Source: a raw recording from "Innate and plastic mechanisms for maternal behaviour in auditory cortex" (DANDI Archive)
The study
Virgin female mice can learn to retrieve isolated, calling pups while co-housed with a mother and litter. The authors imaged calcium in excitatory or inhibitory neurons of the auditory cortex while playing pure tones, recorded pup calls and calls morphed in tempo, at baseline and at stages of co-housing, to ask how much of the sensitivity to pup calls is innate and how experience and oxytocin shape it.

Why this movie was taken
It is one baseline recording of many, not chosen for what it shows, and may be uneventful. Mouse NV36 (C57BL/6 female) was pup-naive, before co-housing. Pure tones in half-octave steps were played; sound times are not stored, so brightening cannot be tied to a given tone. In vivo two-photon imaging of a calcium indicator (type not recorded) in excitatory neurons; a cell brightens as calcium rises with firing. One grey panel, 232 frames, about 0.26 s apart, 0 to 59.14 s, from raw frames 707-940 of 1450. Running mean of 3 frames (0.8 s), light smoothing, fixed contrast, gamma 0.7, enlarged 1.5-fold. No motion or bleaching correction; scale not recorded; the picture may be rotated or mirrored.

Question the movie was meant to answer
Do excitatory neurons in the auditory cortex of a pup-naive female change in brightness during a session of pure tones, and if so which cells and when?

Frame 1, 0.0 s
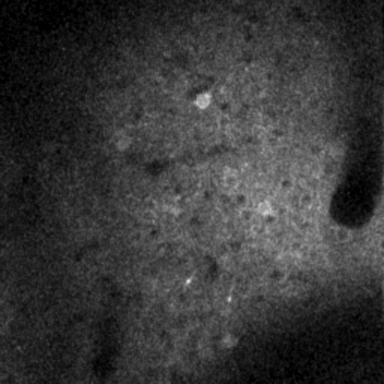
Excitatory neurons of the auditory cortex, probably in the upper layers, sit here in a dense mesh of dendrites and axons, the neuropil, which carries most of the diffuse indicator glow. Sound reaches them through thalamic and local synapses; when a neuron spikes, voltage-gated channels admit calcium, and the indicator brightens within a fraction of a second and fades more slowly as calcium is cleared. In other mouse work, upper-layer neurons fire sparsely and neighbours often prefer different tones, so scattered cells rather than a whole patch may respond. The session asks which cells tones recruit before this female has any pup experience.

At this moment most cells look near rest: their somata barely stand out from the neuropil, some as faint rings around dark centres, as expected if the indicator is kept out of the nucleus. One compact soma is much brighter and looks filled throughout. It may be firing, or it may simply hold much indicator, even in its nucleus; only its change over time can separate these. A dimmer soma in the central neuropil raises the same question. Two bright points with thin tails are probably neurites crossing the focal plane. Blood vessels, lacking indicator, probably account for the large dark blunt-ended shape and other shadows.

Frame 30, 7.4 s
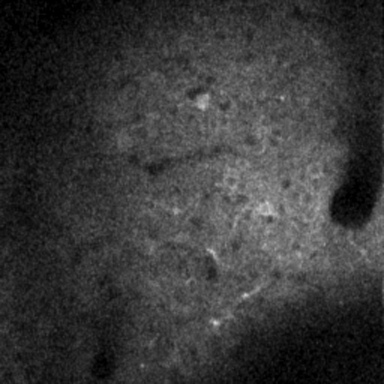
Activity in this patch is brief and scattered, and much of it shows up in neurites rather than cell bodies. The two bright neurite points were nearly gone by 1.3 s, so my earlier reading was incomplete: they probably marked short calcium transients, not just neurites crossing the plane. Two short neurites near the vessels and a small cluster in the central neuropil then brightened together around 1 s and faded within about a second, and a ring-shaped soma at the far edge of the patch stood out only near 2.5 s. A star-shaped neuron, with processes radiating into the neuropil toward the large lower shadow, fired from about 5.6 s and peaked near 6.1 s, its processes faintly lit. Now a curved segment beside a small dark profile and a beaded, interrupted line near the large shadow have lit up. The line is probably one dendrite or axon dipping through the plane, its parent soma out of view. Vessel shadows and ring-shaped somata keep their contrast, which favours calcium over focus shifts.

The compact soma is never lost, but it brightened slightly near 0.5 s, fell to its floor by about 3 s and rose a little again near 4.4 s. Heavy indicator filling would explain the floor, and light firing the small swings. Without sound times, tone-driven and spontaneous firing cannot be separated.

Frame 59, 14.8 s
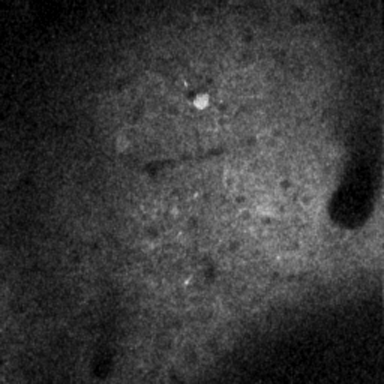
The compact soma has now gone through a clear calcium transient in two steps, so whatever indicator fills it, the cell also fires. It was dim until about 9 s, rose to a first peak near 10.2 s, dipped by 11.0 s, then climbed to a stronger peak around 11.8 s and has since partly faded, still above where it began. A thin process leaving the soma, probably a dendrite, lit up at the second peak and then faded, which argues against a focus shift alone. Two bursts, the second arriving before pumps and exchangers had cleared the first calcium load, would give this stepped climb. The later fall, about half lost in 1.8 s, shows gradual clearance.

The star-shaped neuron fired again first, more strongly than before: its soma peaked near 8.2 s with several processes lit, as a straight process near the large lower shadow also brightened, and its soma then faded over about three seconds. Elsewhere activity stayed brief: a pair of short neurites near the vessels lit at 9.2 s, a ring-shaped soma and nearby neurites at 10.0 s, then points with short processes near 11.8 s. Most somata did not join, which fits sparse firing, whether tone-driven or spontaneous.

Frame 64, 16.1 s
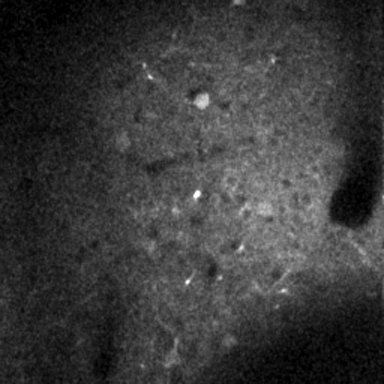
Several neurons and their processes have become active within about a second and a half, the densest activity so far. A compact spot in the central neuropil, smaller than a soma and perhaps a dendrite seen end-on, began to brighten by 14.8 s and was strong by 15.6 s. The star-shaped neuron fired a third time, its soma peaking at 15.4 s. Two pale somata followed, one near the large lower shadow at about 15.6 s and one only partly in view at the patch border at about 15.9 s. A process beside the large vessel and beaded and branched neurites elsewhere lit by 15.9 to 16.1 s. The steep rises fit calcium entering during repeated spikes.

The pale soma near the lower shadow and a neurite point in the neuropil were both lit in the opening second and have now lit together again, as expected if they share a cell or an input. The staggered order fits separate activations linked by common drive, perhaps a tone, although sound times are missing. The view softened slightly near 14.8 s, but vessel shadows and ring-shaped somata were clear again as most of these cells lit, so depth movement explains little of the change. The compact soma held a modest glow, still probably clearing calcium.

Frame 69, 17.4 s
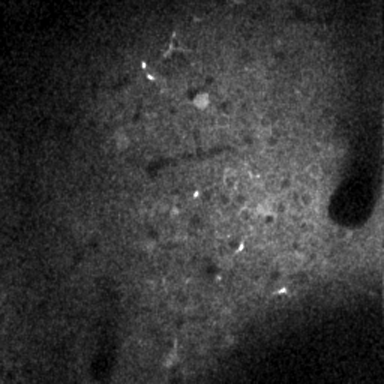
The wave of activity is still spreading through neurites while its first members begin to fade. The process beside the large vessel dimmed by about 17 s, while a three-armed process, perhaps a dendritic branch point, appeared by 16.4 s, peaked near 16.9 s and is already weakening. Two short neurite segments and a pair of points near the three-armed process brightened between 16.1 and 16.9 s and have held, which fits sustained calcium in several separate branches. The central spot peaked around 16.4 s and has started to dim at the same place, as expected from clearance after a burst.

A soma near the patch edge, with an attached process, went through its own transient, rising from about 15.9 s to a peak near 16.5 s and then fading. A ring-shaped soma at the far edge of the patch also brightened modestly near 16.6 s. The two pale somata that fired earlier were already dimming. The compact soma changed little. Vessel shadows and ring-shaped somata were as clear here as at any time in the movie, so these neurites were probably lit by calcium rather than carried into focus. Many lit without a visible active soma, so their parent cells probably lie above or below the plane.

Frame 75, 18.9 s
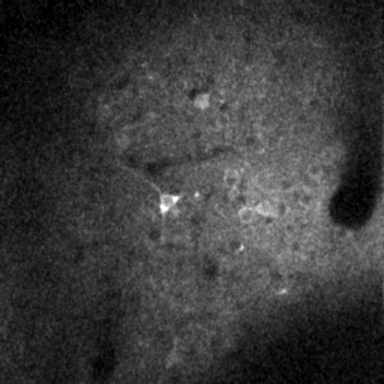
A second neuron has now probably fired very strongly: a soma with bright corners and a dimmer centre, just beyond the small vessel, went from a faint outline at 18.7 s to bright at 18.9 s. Its shape suggests a pyramidal cell, with the dim centre a nucleus from which indicator is excluded. One thin process running toward the vessel and a fainter one on the opposite side lit with it, as expected if spikes spread back into dendrites and opened calcium channels there. The nearby compact soma and vessel shadow barely changed, which favours firing over a focus shift.

Before this, a ring-shaped soma in the central neuropil emerged at 17.9 s, peaked around 18.4 s and then dimmed, probably a weaker transient. The paired neurite points and the central spot faded gradually, which fits calcium clearance better than sudden loss of focus. These cells lit at different times, not as one synchronous group.

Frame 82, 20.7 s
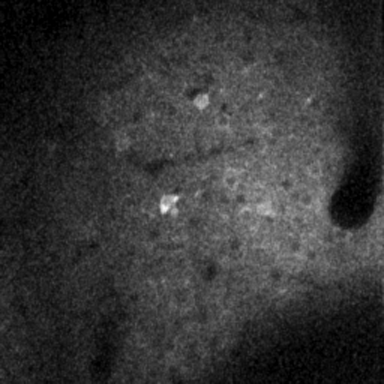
The pyramidal neuron completed its calcium rise and is now recovering. Its soma and both processes brightened together to a peak around 19.5 s, then the processes faded, almost lost by 20.5 s, while the soma stays clearly bright at 20.7 s. That order fits a short burst of spikes invading the dendrites, then faster clearance in thin processes, whose large membrane area relative to volume helps pumps remove calcium; in visual cortex, too, somatic transients rise and decay more slowly than dendritic ones (PMC6974354). The frame averaging smears the rise, so the burst may have been brief. The dim centre nearly filled at the peak, probably from glow of cytoplasm above and below the nucleus.

Around the same peak, several neurite points near the compact soma lit by 19.5 to 19.7 s and had mostly faded by 20.7 s, and the rim of a ring-shaped soma in the central neuropil brightened again near 19.7 s and dimmed. This overlap could reflect shared input, perhaps a tone. Vessel shadows stayed in place, so focus is unlikely to explain it. The compact soma held nearly steady, so recruitment remained selective.

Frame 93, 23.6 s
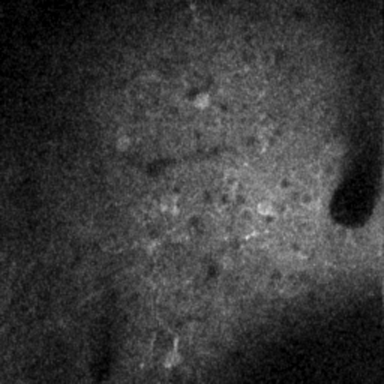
The pyramidal neuron is finishing its calcium recovery while a separate set of neurites fires briefly. Its soma dimmed steadily from 20.7 s to little above the neuropil by about 22.5 s, roughly three seconds after its peak, as pumps and exchangers cleared the calcium. The compact soma stayed visible without a new transient.

A short process in the central neuropil appeared faintly by 21.8 s, was very bright at 22.0 to 22.5 s and had nearly faded by 23.6 s. A neighbouring point, a pair of short segments, and scattered points around the compact soma rose and fell with it; one of those points had also lit near 19.7 s. This shared timing could mean that branches of one neuron, with its soma out of view, carried the same spikes, or that several cells shared input, perhaps a tone. The small vessel's shadow stayed in place, favouring calcium over movement.

From about 23.3 s the edge soma with an attached process, active near 16.5 s, and the star-shaped neuron began to brighten together, and both are lit at 23.6 s. Each is probably starting a new transient.

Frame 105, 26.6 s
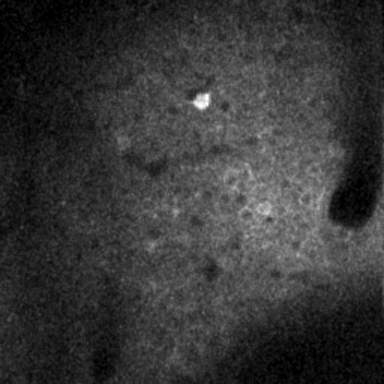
The compact soma (probably the same cell that fired around 11 s) has gone through another strong transient, somewhat smaller than its peak near 12 s. It was dim at 24.1 s, bright by 24.6 s, peaked near 25.1 s, fell about halfway by 25.9 s and is climbing again at 26.6 s. The rise took under a second, which fits spikes packed into a tight burst, and the renewed climb suggests further spikes before the first calcium load was cleared. A thin process lit with the soma but had shrunk to a stub by about 26 s, fitting quicker calcium clearance in thin dendrites.

At 24.6 to 25.1 s a pair of short neurites, one near the small vessel and one farther off, also lit and were gone by about 26 s. The same pair had lit together near 1 and 9.2 s, so they probably share a cell or an input; whether they belong to the compact cell is unproven.

The edge soma with its process and the star-shaped neuron both peaked at 23.8 s and faded by about 25 s, and the star-shaped neuron then rose weakly again near 26 s. Vessel shadows and ring-shaped somata kept their contrast, so calcium, not movement, probably drove these changes. Most other somata stayed quiet.

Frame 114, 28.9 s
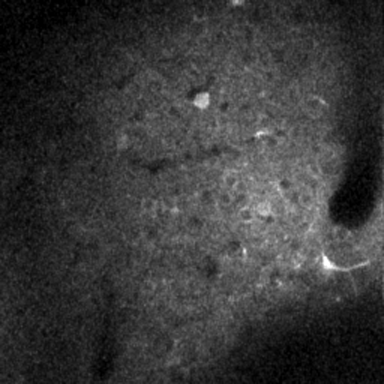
A further neuron has fired strongly, probably in two bursts. Beside the blunt end of the large vessel, an angular soma and its long, curved process, probably a dendrite, went from indistinguishable at 26.6 s to bright by 27.1 s and stronger by 27.6 s. Both partly faded by 28.2 s, then brightened again by 28.7 to 28.9 s. A second wave of spikes before the first calcium load was cleared would produce this partial dip and recovery. Finer branches are clearer in the second rise, perhaps because spikes spread more calcium into them.

By 28.7 s, the pair of short neurites near the small and large vessels had lit again, followed at 28.9 s by scattered points nearer the active cell, and the neuron partly in view at the patch border brightened from about 28 s. Shared input, perhaps a tone, could link them. Vessel shadows held, favouring calcium.

The compact soma reached its second peak at 26.9 s, just as the angular cell began to rise, then fell by half within a second. It rose slightly at 28.7 s, again alongside the angular cell but far more weakly. These overlaps may be chance, but it did not simply keep clearing its earlier burst.

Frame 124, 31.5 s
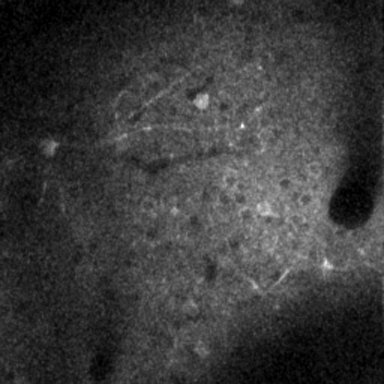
Another neuron has probably just fired, lighting an unusually large part of its arbor. Between 31.0 and 31.5 s a soma at the far side of the patch, away from the large vessel, emerged with two short processes on one side and a long, beaded one running past a faint soma and along the small vessel. Near-simultaneous brightening fits spikes invading the whole cell. The beads may be varicosities or places where the process crosses the plane. Another straight process and a curved one lit too, but their link to this soma is uncertain. The small vessel's shadow and the ring-shaped somata stayed much the same, so calcium probably revealed these processes.

The angular neuron peaked in its second burst near 29.5 s and is clearing it: its long process was nearly gone by 30.7 s, while its soma shrank to a modest glow, again faster in the thin process. The neuron at the patch border stayed lit to about 30.2 s and then faded too. Near the angular cell, two converging neurites appeared by 30.2 s and persisted, perhaps from sustained activity. The compact soma dimmed only slightly.

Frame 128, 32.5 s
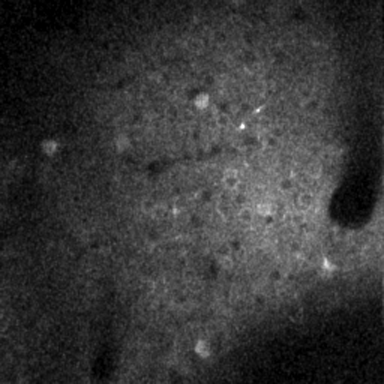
The far-side neuron peaked and began to clear its calcium while a soma beside the large lower shadow fired within half a second of it. The far-side soma was brightest at about 31.7 to 32.0 s, but its beaded, straight and curved companions were nearly lost by 32.0 to 32.3 s, so the processes again went dark before the soma, as expected if thin neurites clear calcium faster. The lower soma was a faint patch at 31.5 s, was clearly brighter by 31.7 s, peaked near 32.0 s and has lost about a third of its rise, a fast entry and slower clearance. No process lit with it. Shared input could link the two cells, though one coincidence may be chance.

The converging neurites near the angular cell faded by 32.3 s. The small vessel's shadow and ring-shaped somata changed little, which favours clearance over loss of focus. The faint soma that the beaded process passed was already visible before it lit and did not brighten, so the process more likely belongs to the far-side neuron. Two neurite points near the compact soma brightened by 31.7 s and stayed lit, perhaps one active branch crossing the plane twice.

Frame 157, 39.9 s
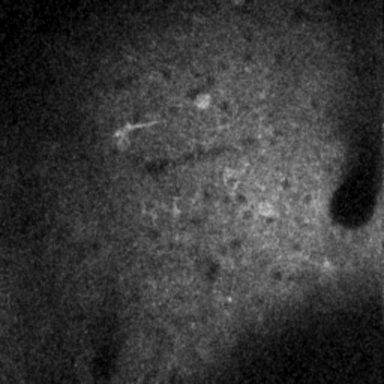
The angular neuron beside the large vessel has fired again and nearly finished recovering. Its soma was still modest at 33.8 s, but by 35.1 s it was very bright, with a curved process and a thin side branch lit, as expected if a burst of spikes invaded its dendrites. The process faded ahead of the soma and was almost lost by 37.4 s, while the soma, bright until about 36.5 s, declined to a faint glow by 39.9 s.

Near the compact soma, a second pair of points joined the first at 33.8 s, outlasted it and, with short neurites nearby, brightened by 35.1 s before fading gradually until about 38.7 s. These are probably separate branches; their overlap with the angular neuron could reflect shared input. The neuron at the patch border fired again alone, peaking near 37.9 s. The far-side and lower somata dimmed smoothly over about three seconds, as expected from calcium clearance.

At 39.9 s a forked process lit against a faint soma near the small vessel. The soma itself barely brightened, so the process may be its dendrite or merely cross it.

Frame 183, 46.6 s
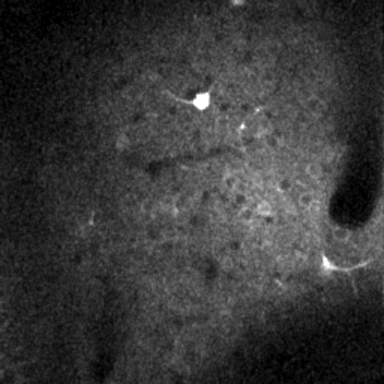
Two neurons that had mostly fired apart have now fired strongly within about half a second of each other. The compact soma held a steady, dim glow until 45.6 s. By 46.6 s it was intensely bright, with one curved process and a short stub on the opposite side lit, as expected if a tight burst of spikes spread into its dendrites. The angular neuron beside the large vessel, which had faded almost into the neuropil by about 43 s, is bright at 46.6 s too, with its curved process and thin side branch. Shared input, perhaps a tone, could link them, but one coincidence may be chance. The small vessel's shadow held, which favours calcium over refocusing.

Before this, activity was brief and scattered. The edge soma with its process fired near 42.5 s and the star-shaped neuron near 43.0 s; the view softened briefly from 42.8 to 43.3 s, but a loss of focus would not brighten a soma. Different neurites lit at 43.3 and 44.0 s. The border neuron brightened from 45.1 s, about a second ahead of the pair, and stayed lit. Near 45.6 s a dim soma brightened with a bright point, a short process and a long branch, which mostly faded a second later.

The forked process was gone by 42.2 s while the faint soma beside it hardly changed, so it more likely just crosses that cell.

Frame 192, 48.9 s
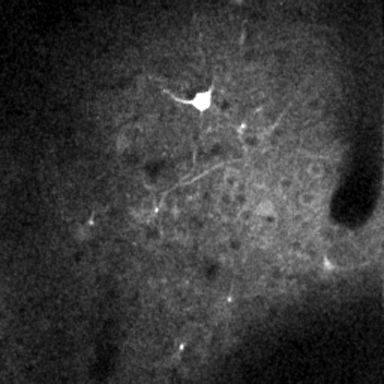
The compact neuron has fired a second burst before clearing the calcium from its first. Its soma dimmed from about 47 to 47.9 s and its curved process nearly vanished, again faster in the thin process. By 48.6 s both had brightened sharply, and at 48.9 s the process is lit farther out than before and the stub opposite is clearer. New spikes probably added calcium to the remaining load and carried it farther into the dendrites. Broken thin segments below the soma may be another of its processes, but continuity is unproven.

The angular neuron mostly recovered by 48.1 s and has shown at most a slight rebound since, so the earlier near-coincidence with the compact cell did not repeat at equal strength.

The dim soma active near 45.6 s, with its bright point and short process, fired again by 48.1 to 48.4 s, just ahead of a long branched neurite and scattered points at 48.6 s. Shared input could explain this near-synchrony. The small vessel's shadow looks interrupted only where lit neurites cross it, so refocusing is not needed to explain them.

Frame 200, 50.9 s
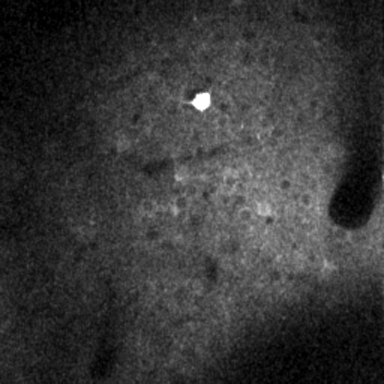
The compact neuron is recovering from its second burst, and its dendrites are clearing ahead of its soma. The curved process, longest around 48.9 to 49.2 s, darkened from its far end inward until only a stub remained at 50.9 s, while the opposite stub was almost gone by about 50.2 s. The far end is probably thinner and took in less calcium, so it sinks into the neuropil glow first. The soma is still so bright that the display clips it, so its own decline cannot be judged.

The angular neuron faded to a faint glow after at most a slight rebound near 49.2 s. The long branched neurite and most scattered points were nearly lost by 49.7 s, about a second after they lit, while vessel shadows and ring-shaped somata kept their contrast; rapid clearance in thin processes is the likelier reason. One point toward the large vessel lit briefly at 49.7 to 49.9 s.

At 50.9 s a faint patch has emerged beside the small vessel, perhaps a soma starting a transient, but it needs to persist to count.

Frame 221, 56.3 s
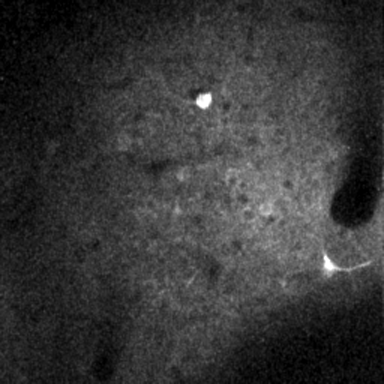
The angular neuron beside the large vessel has fired twice more, recovering partly in between. By 51.7 s its soma and curved process were bright, with a thin branch lit alongside the vessel. The branch was lost by 52.7 s and the curved process nearly so by 53.8 s, ahead of the soma, which was faint by 55.0 s. Around 55.6 s a new burst reached soma and process, and both are still bright at 56.3 s. With the burst near 46.6 s, these come four to six seconds apart; a repeating tone could do that, but earlier gaps were less regular.

The compact soma joined the second of these bursts. It shrank below display clipping by about 55 s, then brightened from 55.3 s to a peak near 55.8 s, within about half a second of the angular cell, while the neuropil around it stayed level. Whether it joined the burst at 51.7 s cannot be told, because its soma was still clipped. The repeat pairing makes shared input more plausible, though not shown.

The faint patch beside the small vessel did persist: the soma peaked near 51.5 s with a thin process, again more strongly near 53.2 s and once more near 55.2 s, then had mostly faded by 56.3 s. These are probably three bursts, the first and last close to those of the angular cell. A slight drift late on may have hastened its loss.

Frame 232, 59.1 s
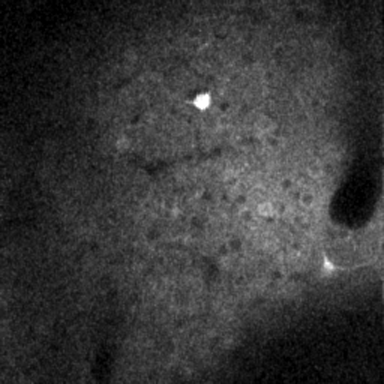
The compact and angular neurons probably both fired again, within about half a second of each other. After its burst near 56 s, the angular cell's soma shrank and its process was almost lost by 57.3 to 57.6 s. By 58.4 s both had partly recovered, less strongly than before, as expected from a smaller burst adding to leftover calcium. The compact soma was dimming until about 57.6 s, then brightened from 57.9 to 58.9 s, and its process stub reappeared and persists at 59.1 s. This third near-coincidence, after those near 46 and 55.6 s, strengthens shared input as an explanation, though both cells have also fired alone.

The ring-shaped soma in the central neuropil held steady and vessel shadows changed little, which argues against a large focus change at the rise. Two short neurites lit briefly, one near 56.8 s, another near 58.6 s.

Over this minute, several neurons fired repeatedly while most stayed quiet; without sound times, tone responses remain unproven.

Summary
Excitatory neurons here receive thalamic and local synaptic input; when they spike, calcium enters through voltage-gated channels, and pumps and exchangers then remove it. Over this minute activity was sparse, and two neurons gave the largest signals. The compact neuron had transients near 10 and 12 s, 25 and 27 s, an intense pair of bursts at 46.6 and 48.6 s that lit its dendrites, and smaller rises near 55.8 and 58.9 s. The angular neuron beside the large vessel was indistinguishable until 27 s, then brightened near 27.6, 29.5, 35, 46.6, 52, 56 and 58.4 s. Three dimmer somata also fired repeatedly: a star-shaped cell (near 6, 8.2, 15.4, 23.8 and 43 s, and weakly near 26 s), a cell at the patch border (16, 29, 38 and 45.6 s) and an edge soma with a process (16.5, 23.8 and 42.5 s). A pyramidal-shaped cell peaked once near 19.5 s, and the far-side and lower somata once each near 32 s. Processes usually faded before their somata, as in other cortex, where dendritic transients decay faster (PMC6974354). Short neurites flashed throughout, most densely at 15 to 17 s, many without a visible soma. Most somata stayed near resting brightness. Vessel shadows and ring-shaped cells kept nearly constant contrast, including at 15 to 17 and 32 s; the clearest softening, at 42.8 to 43.3 s, was slight, so focus explains little of this activity.

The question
Partly answered. Some excitatory neurons in this pup-naive female clearly change brightness during the session. The angular cell is the best case: absent at 0.0 and 17.4 s, bright with its dendrite at 28.9 and 46.6 s, and partly bright at 59.1 s. The compact cell is visible throughout but far brighter at 46.6 s, with a process lit, than at 17.4 s. The pyramidal-shaped cell at 18.9-20.7 s is a third convincing transient, and the star-shaped cell, with its processes lit at 8.2 s, a fourth. Isolated neurites are real signals more often than not, but their parent cells are unknown. The movie cannot show whether any tone caused these events, or which frequency a cell prefers, because sound times are missing.

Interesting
1. The compact and angular neurons rose within about half a second of each other near 46, 55.6 and 58 s, with weaker overlaps near 27 and 28.7 s, but also separately, as at 11-12 and 35 s; the compact soma was clipped at 52 s. They could share input or a brain-state change. Sliding one trace against the other matched the rises as well in only about 3% of shifts, which is suggestive for a pair chosen after the fact. Confidence in a real link is low to moderate. Test: motion-correct all 1450 frames, repeat the shift test, and align both traces with sounds, pupil size and running.

2. Short neurites flashed without a visible active soma, as in the bright points at 17.4 s, and some returned at the same place: one pair near the vessels lit together near 1, 9.2, 24.8 and 28.8 s. They could be dendrites of out-of-plane neurons, axons, or sites of local dendritic calcium events. That most are active is likely; local events are speculative. Test: fast volumetric imaging with sparse labelling and a calcium-insensitive second fluorophore to exclude movement.

3. The compact soma looks filled, while other cells show dark centres. Indicator may have entered its nucleus, which in other work accompanies long expression and weaker responses (PMC9699699). Yet this cell was among the most active, and it lost half its rise within about a second after 26.9 s, much like its neighbours, so impaired function or slow kinetics is not evident; frequent firing could explain its brightness. Confidence is moderate for filling, low for cause. Test: z-stacks, a nuclear marker, and repeat imaging over weeks.

